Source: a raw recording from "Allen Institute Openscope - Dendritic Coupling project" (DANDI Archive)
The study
The authors image GCaMP6f in layer 2/3 or layer 5 pyramidal neurons of awake head-fixed mice, at two depths at once, to ask whether coupling between apical dendrites and cell bodies depends on how well visual input matches predictions. Mice were habituated to Gabor-patch sequences and natural movies, whose patterns were violated in later sessions.

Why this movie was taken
It is one recording of many, not chosen for what it shows, and may be uneventful. Female mouse 621603 (Rbp4-Cre;Camk2a-tTA;Ai93, 173 days), lateromedial visual area, layer 5 neurons; brightening reports calcium rises with activity. Left: nominal depth 30 µm, aimed at apical dendrites. Right: 345 µm, aimed at cell bodies. A bright cell can ghost at the same spot in the other panel. Clip 0 to 44.41 s, 160 frames, each averaging 3 raw frames (10.7 Hz), so fast changes are blurred. Motion-corrected and denoised; fixed contrast set separately per panel, gamma 0.7. Scale not recorded. Gabor sequences run throughout, repeating every 1.5 s (four 0.3 s images, 0.3 s blank); surprise sequences at 7.9 to 10.6 s and 28.9 to 33.1 s. Recorded mean running speed is 0 throughout.

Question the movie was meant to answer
How does calcium activity in each plane vary over time, and does it differ between regular and surprise sequences?

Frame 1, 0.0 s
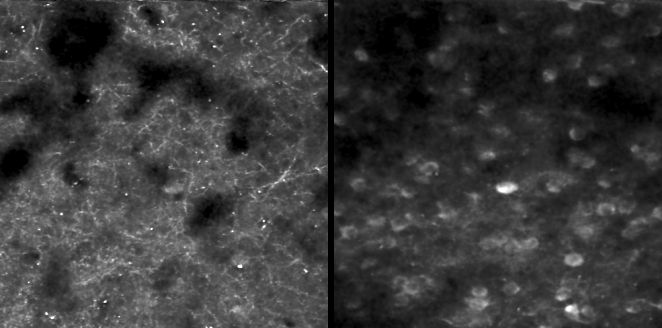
Layer 5 pyramidal neurons span the cortical depth: their cell bodies lie deep, and each sends an apical dendrite up to branch into a tuft near the pia. In general, feedback and other long-range inputs contact the tuft, whereas basal and perisomatic inputs act nearer the soma. Spikes can travel back up the dendrite, and dendritic calcium spikes can promote bursts, so the two compartments may act together or apart. The experiment asks whether a violated Gabor sequence changes that relationship. GCaMP6f reports the calcium that enters during this activity, rising quickly and decaying over hundreds of milliseconds.

In the superficial plane, fine branching processes and bright puncta fit tuft branches and small neurite cross-sections, with dark gaps probably where surface vessels block light. In the deep plane, many somata appear as dim rings because the indicator is largely excluded from their nuclei. One cell near the centre is bright and filled; it may be firing strongly, or may simply hold indicator in its nucleus, which later frames can help separate. The faint oval at the matching spot among the dendrites is probably its ghost. The mouse is stationary and seeing regular sequences, and most somata look dim, consistent with sparse activity, though one frame cannot establish a baseline.

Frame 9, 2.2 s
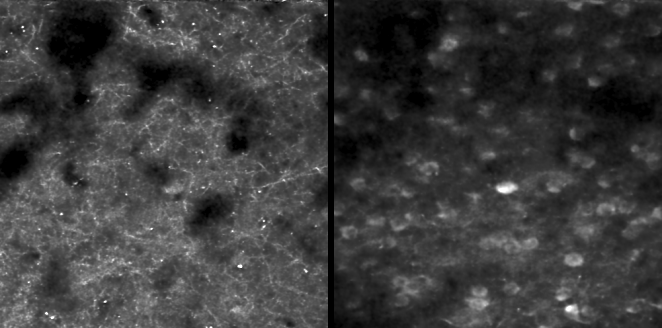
Individual layer 5 neurons are firing at different times while most of the population stays near its starting level, as expected for sparse activity during regular sequences. One deep soma, dim until 2.0 s, lights up as a ring by 2.2 s. A rise this quick fits calcium entering during a brief burst of spikes, with the cytoplasm reporting it and the nucleus staying darker. Another soma, bright at the start, fades within about 0.8 s, probably as calcium is cleared after activity that began before the clip.

In the tuft plane, a forked dendrite loses most of its extra signal within 0.3 s and only declines from there. A separate dendritic segment at the edge of the field, also bright at the start, dims by about 1 s and then brightens again at 1.7 to 2.0 s. The two were active together once but not the second time, so they may belong to different neurons, or the later event may have stayed local to one branch. Nothing here links either to a soma. The filled central cell stays steadily bright, which favours indicator in its nucleus over a passing burst.

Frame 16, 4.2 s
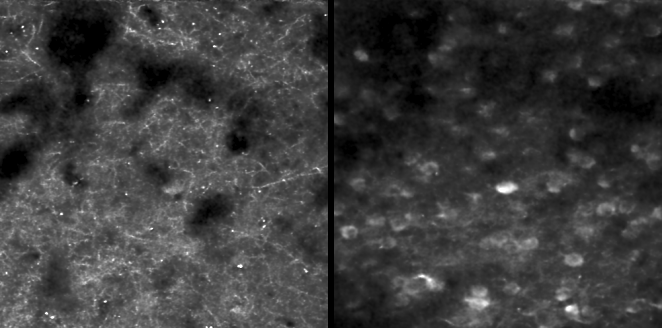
Activity keeps passing between individual neurons rather than recruiting the population, still during regular sequences. The soma that lit up at 2.2 s has lost about two thirds of its added signal by 2.8 s but stays somewhat above its starting level, consistent with a burst followed by calcium clearance and perhaps a few later spikes. A second soma brightens between 2.2 and 2.8 s and has faded by 3.4 s, so each neuron is probably responding to its own mix of inputs.

In the tuft, three dendritic segments in one corner of the field flash together at 3.6 to 3.9 s, roughly doubling in brightness, and all are fading by 4.2 s while branches elsewhere barely change. Their shared time course suggests branches of one tuft. In primary visual cortex, tuft branches of one layer 5 neuron nearly always show calcium events together, and branch-specific events are rare (PMC6974354). A dendritic spike or a back-propagating burst from a soma outside the imaged plane would fit.

By 3.9 s, a curved strip beside a cluster of deep somata becomes bright and stays so at 4.2 s, probably one cell's cytoplasm and an adjoining process. It is still dim at 3.6 s, when the tuft segments have already risen, so the tuft event began first; timing alone cannot show whether they belong to the same neuron.

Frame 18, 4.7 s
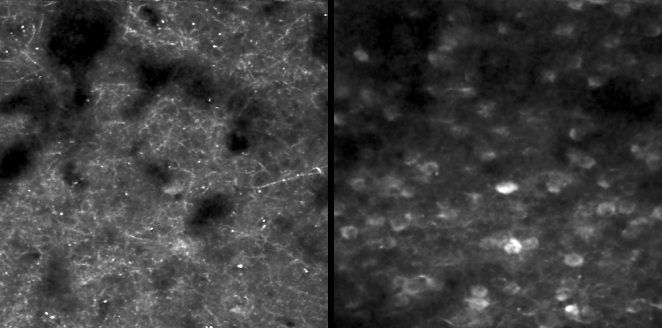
A layer 5 neuron now fires strongly while its immediate neighbours stay quiet, so nearby cells can share the same stimulus without being recruited together. Its soma, barely visible among adjacent cells at 4.2 s, is about three times brighter by 4.5 s, then dims slightly by 4.7 s. The steep rise suggests a burst of spikes that has probably already ended, with calcium now being cleared. Its cytoplasm outlines a darker centre, unlike the steadily filled central cell.

The tuft plane gains a hazy patch at the matching spot, brightest at 4.5 s and fading with the soma. That is best read as the soma's ghost, not as dendritic activity coupled to it. A thin tuft dendrite near the edge of the field, well away from this patch, does rise in the same frame, by about 60%, and has lost some signal by 4.7 s. It could belong to this neuron or to another active one, since no trunk can be traced. Most other tuft branches change little.

The curved strip beside the other somata fades at 4.5 s and is faint by 4.7 s, as expected after brief calcium entry. Regular sequences continue, so this strong response needs no surprise.

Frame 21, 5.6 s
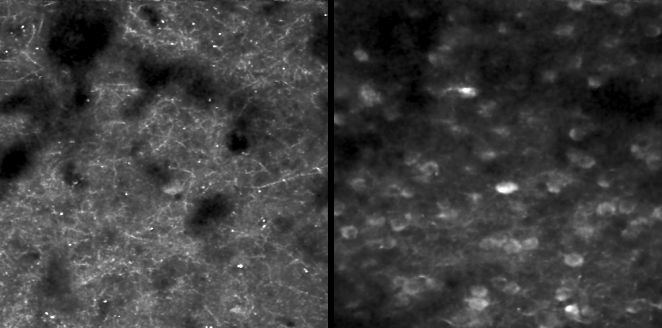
Activity moves on to other layer 5 neurons as the cell that fired at 4.5 s recovers. That soma has lost most of its signal by 5.0 s and sits near its neighbours' level by 5.3 s, so calcium entry has stopped and clearance has outpaced it. Its hazy counterpart in the tuft plane disappears too, supporting the ghost reading.

A flattened soma with a thin lateral process, already faintly visible, brightens sharply between 5.0 and 5.3 s and is brighter still at 5.6 s. Sustained or repeated spiking would keep calcium rising this way. The process, probably a proximal dendrite, brightens modestly alongside it, perhaps because spikes spread into it from the soma. A distant second soma climbs more weakly over the same period, which may reflect shared drive or coincidence.

Most tuft branches hold steady, so these somatic responses have no clear partner in the imaged tuft. Their own branches may lie outside that field.

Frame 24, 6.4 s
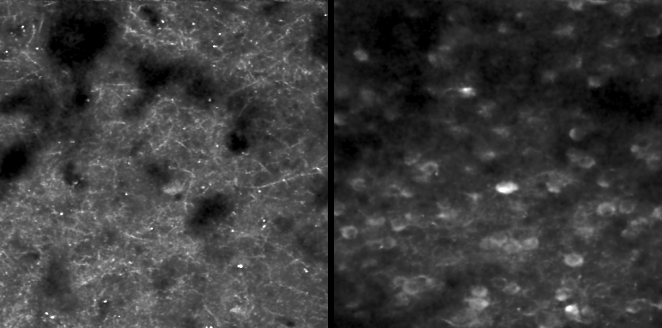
Two layer 5 neurons are recovering from their bursts, and no new cell visibly takes over. The flattened soma dims step by step after 5.6 s, and its lateral process dims with it, but faster: by 6.4 s the soma still holds about two thirds of its added signal and the process less than a third. The shared onset supports the process belonging to that neuron. A thin process has much surface for its volume, so its pumps can lower calcium sooner than those of the soma.

The weaker, more distant soma falls faster too, keeping only about a quarter of its added signal by 6.4 s, when it is almost lost in the background. The difference is in the proportion lost, so it is not explained just by a smaller starting signal. Either the flattened soma is still firing occasionally, or it buffers and clears calcium more slowly. The overlapping rise of the two cells fits a shared input, but one coincidence is weak evidence, and GCaMP6f's slow decay hides when the spikes ended.

The tuft shows no clear change during this recovery. Regular sequences are still playing, so this quieter stretch gives part of the baseline for the coming surprise.

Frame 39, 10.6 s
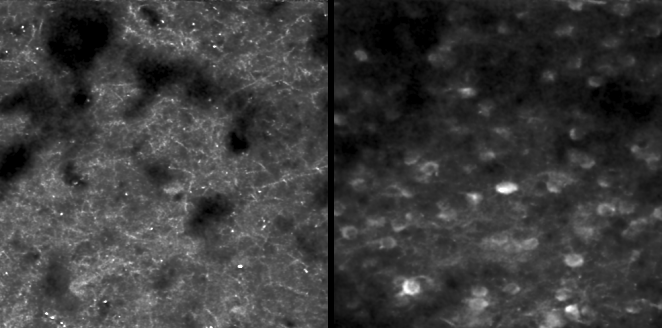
Surprise sequences begin at 7.9 s, and layer 5 still responds through individual neurons rather than as a population. The filled central cell shows a small calcium rise at 7.0 to 7.5 s, before the surprise block, with its tuft-plane ghost rising too. A small distant soma brightens by 8.1 s and reaches about 3.5 times its resting level at 8.4 s, when a second, larger soma that was inconspicuous at 7.8 s also fires strongly. A straight tuft dendrite lights up along its length with the same early onset as the small soma. They may be one neuron or separate ones sharing a drive; no traceable connection decides this. The faint patch above the larger soma in the tuft plane is probably its ghost. In an earlier dataset of this design only the fourth image of a surprise sequence was changed (PMC10860604). If that holds here, these responses came before any violation.

A shorter tuft segment brightens at 9.2 s and another distant soma at 9.5 s. As the last image of the surprise plays, a deep soma near the field's edge triples its signal by 10.3 s, and at 10.6 s a ring-shaped soma in a cluster flares, with a probable tuft-plane ghost, along with a small cell with fine processes beside the filled central cell. Their timing fits a response to the changed image, but similar bursts occurred during regular sequences.

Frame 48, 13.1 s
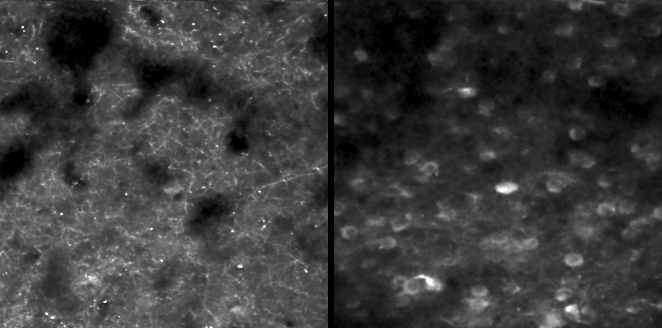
With regular sequences back, layer 5 neurons keep firing one after another, so these bursts do not depend on ongoing surprise. The ring-shaped soma that flared at 10.6 s has lost most of its signal by 11.2 s, when another soma brightens. That second cell has largely dimmed by 11.5 s, which suggests only a short burst. The flattened soma also brightens at 10.9 to 11.2 s.

The strongest burst of this stretch comes from the deep soma near the field's edge that was active at 10.3 s. Still above rest, it fires again and reaches nearly five times its resting level at 12.0 s, then holds a long tail of calcium, probably because spiking continues at a lower rate.

At 12.8 s a curved process beside the ring-shaped soma brightens, and by 13.1 s it is intense along with the cell body it appears to join. This is probably the strip active near 4 s. It stayed faint while the adjacent ring-shaped soma flared, and that soma stays fairly dim now, so the two are probably separate neurons with different inputs despite touching in the image. The hazy tuft-plane patch at 13.1 s matches the curved cell's position and is probably its ghost. A tuft segment near the upper vessel flashes at 10.9 to 11.2 s, overlapping the bursts of two somata, but no traceable connection links it to either.

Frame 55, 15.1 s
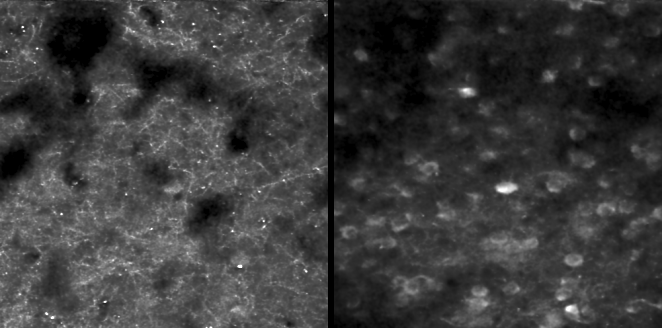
Calcium is clearing from the cell with the curved process while activity shifts to other layer 5 neurons under regular sequences. Its process and soma dim together, losing much of their signal by 13.7 s and approaching resting level by about 14 s, as expected once a burst stops. The ring-shaped soma touching them stays steady throughout, further support for two separate neurons. The hazy tuft-plane patch disappears on the same schedule, which fits a ghost.

The flattened soma, probably the one that fired near 5.6 s, brightens again from 13.1 s to about 13.7 to 14.0 s along with its lateral process, then both dim. Repeated activity in one cell while most neighbours stay quiet suggests strong drive or excitability of its own, not a population-wide response. A small distant soma then brightens by 14.8 s and more by 15.1 s.

Tuft branches show no clear change, so these somatic events have no visible dendritic partner here.

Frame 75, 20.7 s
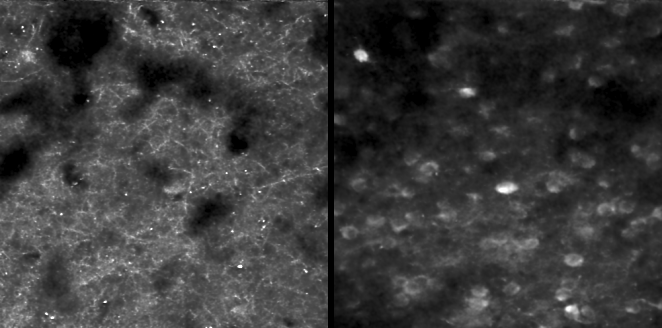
Single layer 5 neurons keep firing in turn under regular sequences. A ring-shaped soma that was already moderately bright at 15.1 s is intense by 15.6 to 15.9 s, falls by 17.0 s and is near its earlier level by 17.9 s, as expected when a burst ends and calcium is cleared. The small distant soma seen at 15.1 s has faded by 15.9 s, so its activity was also brief. A different deep soma at the field's edge doubles its signal at 16.8 s and rises again at 18.4 s. In the tuft, a short dendrite with two bright stretches flashes at 16.5 s, without a traceable parent.

The flattened soma has not returned to rest since 13.7 s and climbs again to more than four times its resting level at 18.7 s, so this cell is probably firing in repeated bouts that refill calcium before it clears. Two hazy somata on the far side of the filled central cell brighten modestly around 17.9 s.

Later, a soma far from these cells rises from dim at 19.8 s to one of the brightest at 20.7 s, implying strong recent spiking. Its neighbours stay quiet. Hazy tuft-plane patches match the ring-shaped soma and this last one in place and time, so they are probably ghosts and not evidence of coupling.

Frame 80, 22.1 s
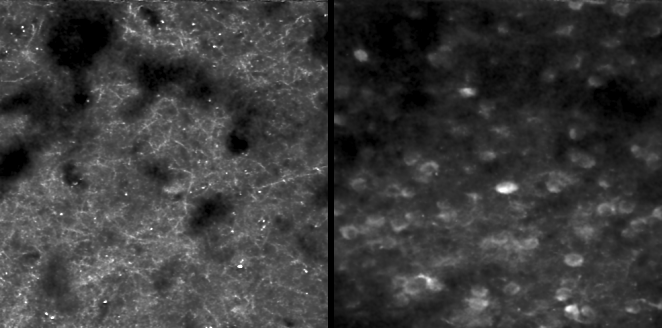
One layer 5 neuron clears its calcium while another, far across the field, begins a new burst, still under regular sequences. The soma that was so bright at 20.7 s holds most of its signal at 20.9 s, then fades steadily through 21.5 s and remains only moderately bright at 22.1 s. Its spiking has therefore probably stopped or slowed, although calcium may not be fully back to rest. Its hazy tuft-plane patch fades alongside it, again as expected of a ghost.

The curved process, probably the one active near 4 and 13 s, brightens slightly at 21.8 s and sharply by 22.1 s with the cytoplasm it adjoins. The ring-shaped neighbour changes much less, supporting separate neurons. This cell has now fired repeatedly during regular sequences, yet most of their 1.5 s repeats leave it quiet, so the images alone do not reliably drive it; ongoing network state or its own excitability probably matters. Most tuft branches hold steady.

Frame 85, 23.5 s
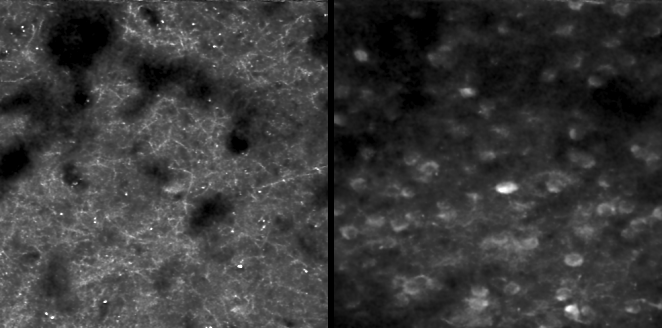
The cell with the curved process has stopped its burst, and activity passes to a cell with fine processes just below the filled central cell, still under regular sequences. The curved process and its adjoining cytoplasm lose much of their signal by 22.3 s and are well down by 22.6 s. About a quarter of the added signal remains half a second after the peak, much as after 13.1 s. This burst peaked lower, which suggests fewer spikes and a smaller calcium load, while the speed of clearance looks unchanged. The ring-shaped neighbour again stays steady.

The fine processes brighten by 22.6 s, roughly double at 22.9 s, and lose most of that by 23.5 s, so calcium entry was brief. They are not the small cell that flared on the other side of the filled cell at 10.6 s, and these processes stayed quiet then. The filled cell keeps its brightness throughout, and so does its unsaturated ghost in the tuft plane, so the processes probably belong to a separate neuron.

Tuft branches show no clear response matching either event.

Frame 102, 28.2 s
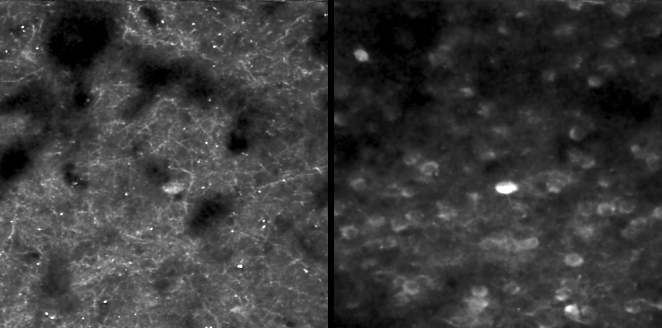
Activity passes through a few separate layer 5 neurons under regular sequences and then reaches the filled central cell, which shows a clear calcium rise while most cells stay quiet. It begins to brighten by 27.4 s, peaks at 27.7 to 27.9 s and is already dimming at 28.2 s, though still almost uniformly saturated. Its ghost in the tuft plane, which is not saturated, brightens by about half on the same schedule, so the rise is real. Nuclear indicator may still explain the cell's high resting signal, but it plainly responds to activity. The rise precedes the second surprise at 28.9 s, so surprise did not trigger it.

The fine processes just below this cell flare again at 24.3 s and fade by 25.1 s, then stay quiet while it brightens, further support for a separate neuron. The distant soma that burst near 20.7 s fires again at 26.0 s, to more than three times its resting level, and rises once more by 28.2 s. The flattened soma loses signal gradually over several seconds, probably because its firing tapers off.

In the tuft, a thin dendrite near the field's edge stands out by 28.2 s, with no traceable link to the filled cell.

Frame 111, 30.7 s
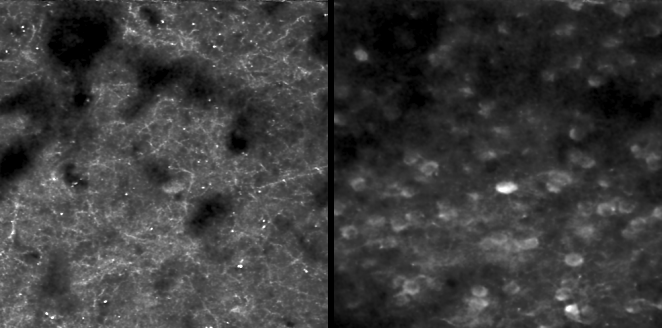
The second surprise begins at 28.9 s, and these layer 5 neurons show no population-wide response to its opening. Several cells are active just before it: the small distant soma that fired at 8.4 s doubles its signal at 28.5 s, and the soma that burst at 2.2 s rises at 28.5 to 28.8 s. Both are falling as the surprise starts. The ring-shaped soma that flared at 10.6 s then brightens modestly, by about half, at 29.9 to 30.2 s and is fading by 30.7 s. That rise comes around the last image of the first surprise sequence, as its earlier flare did, which makes it a cell to watch.

The filled central cell recovers from its pre-surprise rise. It has dimmed steadily since 27.9 s, and the ghost fades with it, with half the added signal gone in under a second and nearly all of it by about 30 s. That is not clearly slower than in the ring-shaped cells.

In the tuft, the short dendrite at the field's edge flashes at 28.5 s, is weaker by 29.0 s and brightens again by 30.7 s. Its first flash precedes the surprise, so the second need not be caused by it. The first coincides with the small distant soma's event, but that soma fired at 8.4 s without this dendrite, so the link is weak. The second has no obvious somatic partner.

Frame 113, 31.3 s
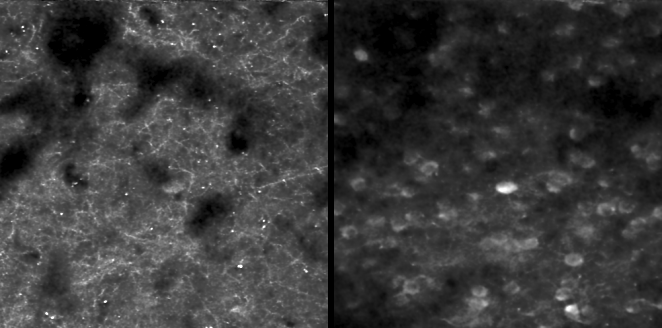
Layer 5 passes through a quiet stretch midway through the second surprise: no soma starts a burst, and the diffuse signal between the deep cell bodies falls modestly from 30.7 to 31.3 s. That haze probably sums many unresolved dendrites, axons and out-of-focus cells, so its decline suggests slightly less shared activity, although a small focus shift could also contribute. Several ring-shaped somata soften with it, while the filled central cell stays bright.

In the tuft, the short dendrite at the field's edge loses about half of its added signal by 31.0 s and is near its resting level at 31.3 s. Its second flash was therefore brief, and nearby branches barely change. No deep soma shows a matching burst, which fits a local dendritic event or a parent cell outside the imaged field. Continued surprise is not sustaining activity in this branch.

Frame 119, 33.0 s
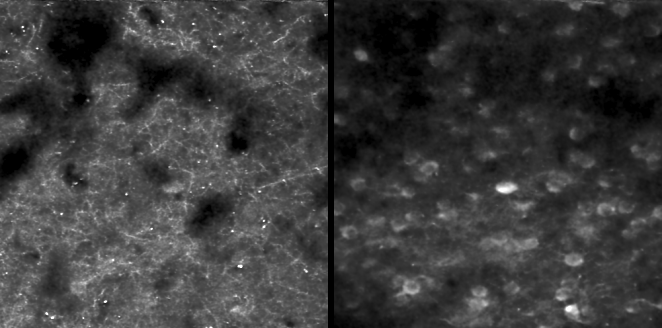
A few layer 5 neurons become active just before the second surprise ends at 33.1 s, while most deep cells stay near their earlier level. The ring-shaped soma in the cluster is quiet through 32.7 s, then brightens sharply by 33.0 s along with the short process beside it, with the adjoining cluster members little changed. This is the cell that flared at 10.6 s, as the first surprise ended, and rose modestly near 30 s. All three rises fall around the last image of a surprise sequence, the image that was changed in an earlier dataset of this design (PMC10860604). It has not responded to every surprise sequence, but none of the regular sequences so far drew a rise as large, so it is the best candidate here for a surprise-related response. A handful of repeats cannot prove it.

The fine processes below the filled central cell brighten at about 32.1 s and more at 33.0 s, which fits modest spiking followed by renewed calcium entry. Their flares during regular sequences argue against a need for surprise. Another bright deep soma rises briefly at 32.4 s. The filled cell itself barely changes.

In the tuft, a thin dendrite near the field's edge becomes distinct by 33.0 s. Its timing overlaps these deep events, but it stayed quiet at 10.6 s and no traceable connection links it to either cell.

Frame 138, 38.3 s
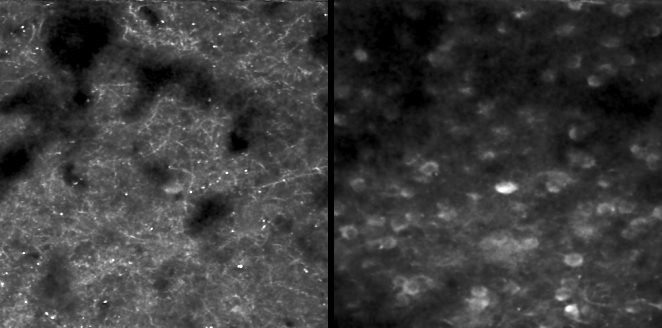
Several tuft dendrites are active together at 35.8 s, the most widespread coordinated dendritic event so far, about 2.7 s after surprise ended. Five separate segments around the upper vessels start to rise at 35.5 s, reach about twice their resting level at 35.8 s and have largely faded by 36.3 s. None has flashed this way earlier in the clip. Such matched time courses suggest branches of one tuft carrying a dendritic calcium spike or back-propagating burst, as is usual for layer 5 neurons in primary visual cortex (PMC6974354), although shared input to several neurons is possible. A deep soma roughly beneath them doubles its signal on the same schedule, making it a candidate parent. Its larger burst at 2.2 s lit none of these segments, so the link is uncertain, although many somatic events in such neurons fail to reach the tuft.

Earlier, the ring-shaped soma that began firing at 33.0 s peaks at 33.2 to 33.5 s at more than three times its resting level. Another distant soma fires strongly at 33.8 s and is near its earlier level by 34.6 s, when the first rises briefly again, so the first clears later because it keeps firing. The second's tuft-plane patch comes and goes with it, as a ghost would. The fine processes below the filled cell fade by 34.6 s. A different ring-shaped soma doubles its signal at 36.0 to 36.3 s, and by 38.3 s a small distant soma has fired again and a thin deep process stands out.

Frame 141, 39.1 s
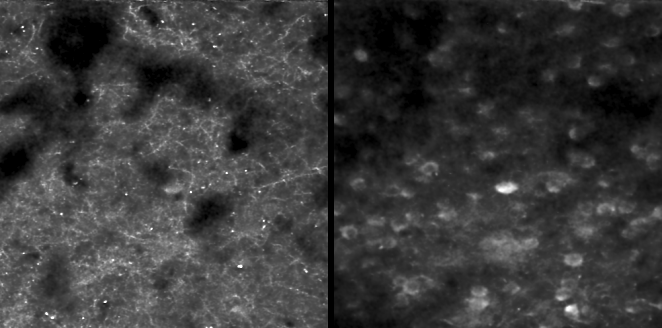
Layer 5 is settling after two brief calcium events under regular sequences. The thin deep process noted at 38.3 s is clearest at 38.5 s, fades by 38.8 s and is mostly lost in the background by 39.1 s, so calcium entry was short. Its large surface relative to its volume probably helps it clear calcium quickly. The bright soma nearby barely changes, so nothing ties the process to that cell; it could be a dendrite or an axon whose parent lies out of plane.

A hazy soma, probably just out of focus beside the row of ring-shaped cells, peaks in the same frame at about twice its resting level and is still elevated at 39.1 s. It could share a drive with the process, but one coincidence does not show it. Its tuft-plane patch rises and falls with it, as a ghost would. The small distant soma that fired at 38.3 s has faded, and the haze between cell bodies falls a little, consistent with slightly lower shared activity, although a small focus shift could do the same. The filled central cell stays bright.

Tuft branches hold steady, so the coordinated dendritic event of 35.8 s has not recurred here, and the deep process has no visible tuft partner.

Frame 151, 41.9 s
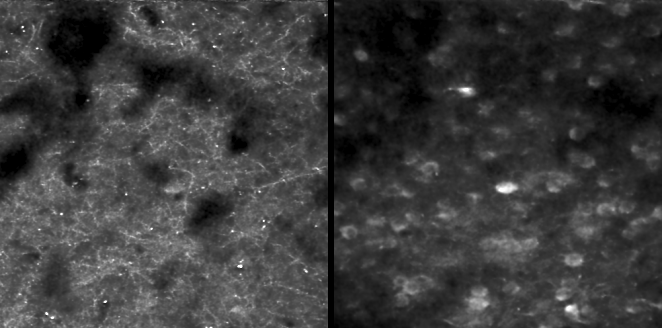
One layer 5 neuron fires strongly and keeps its calcium high under regular sequences while most of the population stays quiet. It is probably the flattened cell active near 5.6 and 13.7 s. Its soma is dim at 40.5 s, when its lateral process is already slightly clearer; both are intense by 41.1 s and still bright at 41.9 s. Holding this level for about 0.8 s suggests repeated spikes refilling calcium as it is cleared. The early process signal could reflect dendritic input before the burst, but it is faint and a small focus shift could also explain it. Recurrence of this cell's activity without surprise again points to its own inputs or excitability.

A distant, hazier soma brightens alongside it at 41.1 to 41.3 s but is dimming by 41.9 s, so it probably fired more briefly. Earlier, a cell in a deep cluster rises modestly at 39.7 s and settles by 40.5 s. Most tuft branches hold steady, so no dendritic partner is visible.

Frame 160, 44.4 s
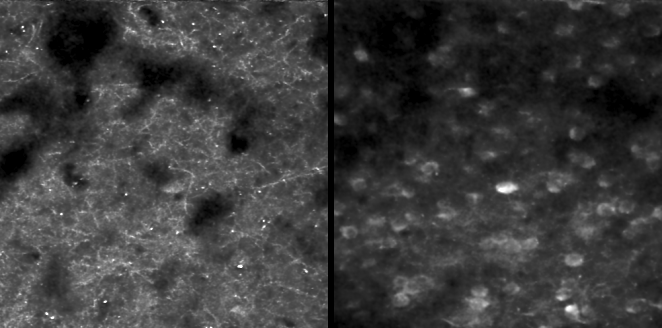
The flattened layer 5 neuron is recovering from its burst, and activity elsewhere stays sparse under regular sequences. Its soma and lateral process fade together from 41.9 s, each losing roughly half or less of its added signal by about 43.0 s. The soma then nearly levels off and still stands out at 44.4 s, at more than twice its level before the burst. Because it was dim at 40.5 s, this is not its resting brightness; residual calcium, slow clearance or occasional further spikes would explain it, and this cell has held long tails after earlier bursts too.

By 44.4 s, a soma in a deep cluster brightens modestly while the cells touching it change little, probably the start of a small response. The filled central cell stays bright, and tuft branches show no clear change or partner for either soma.

Across the clip, individual neurons burst during both regular and surprise sequences, with no visible population-wide surprise response. One ring-shaped soma had its three largest late-sequence rises in surprise sequences, a possible cell-specific effect that five surprise sequences are too few to establish.

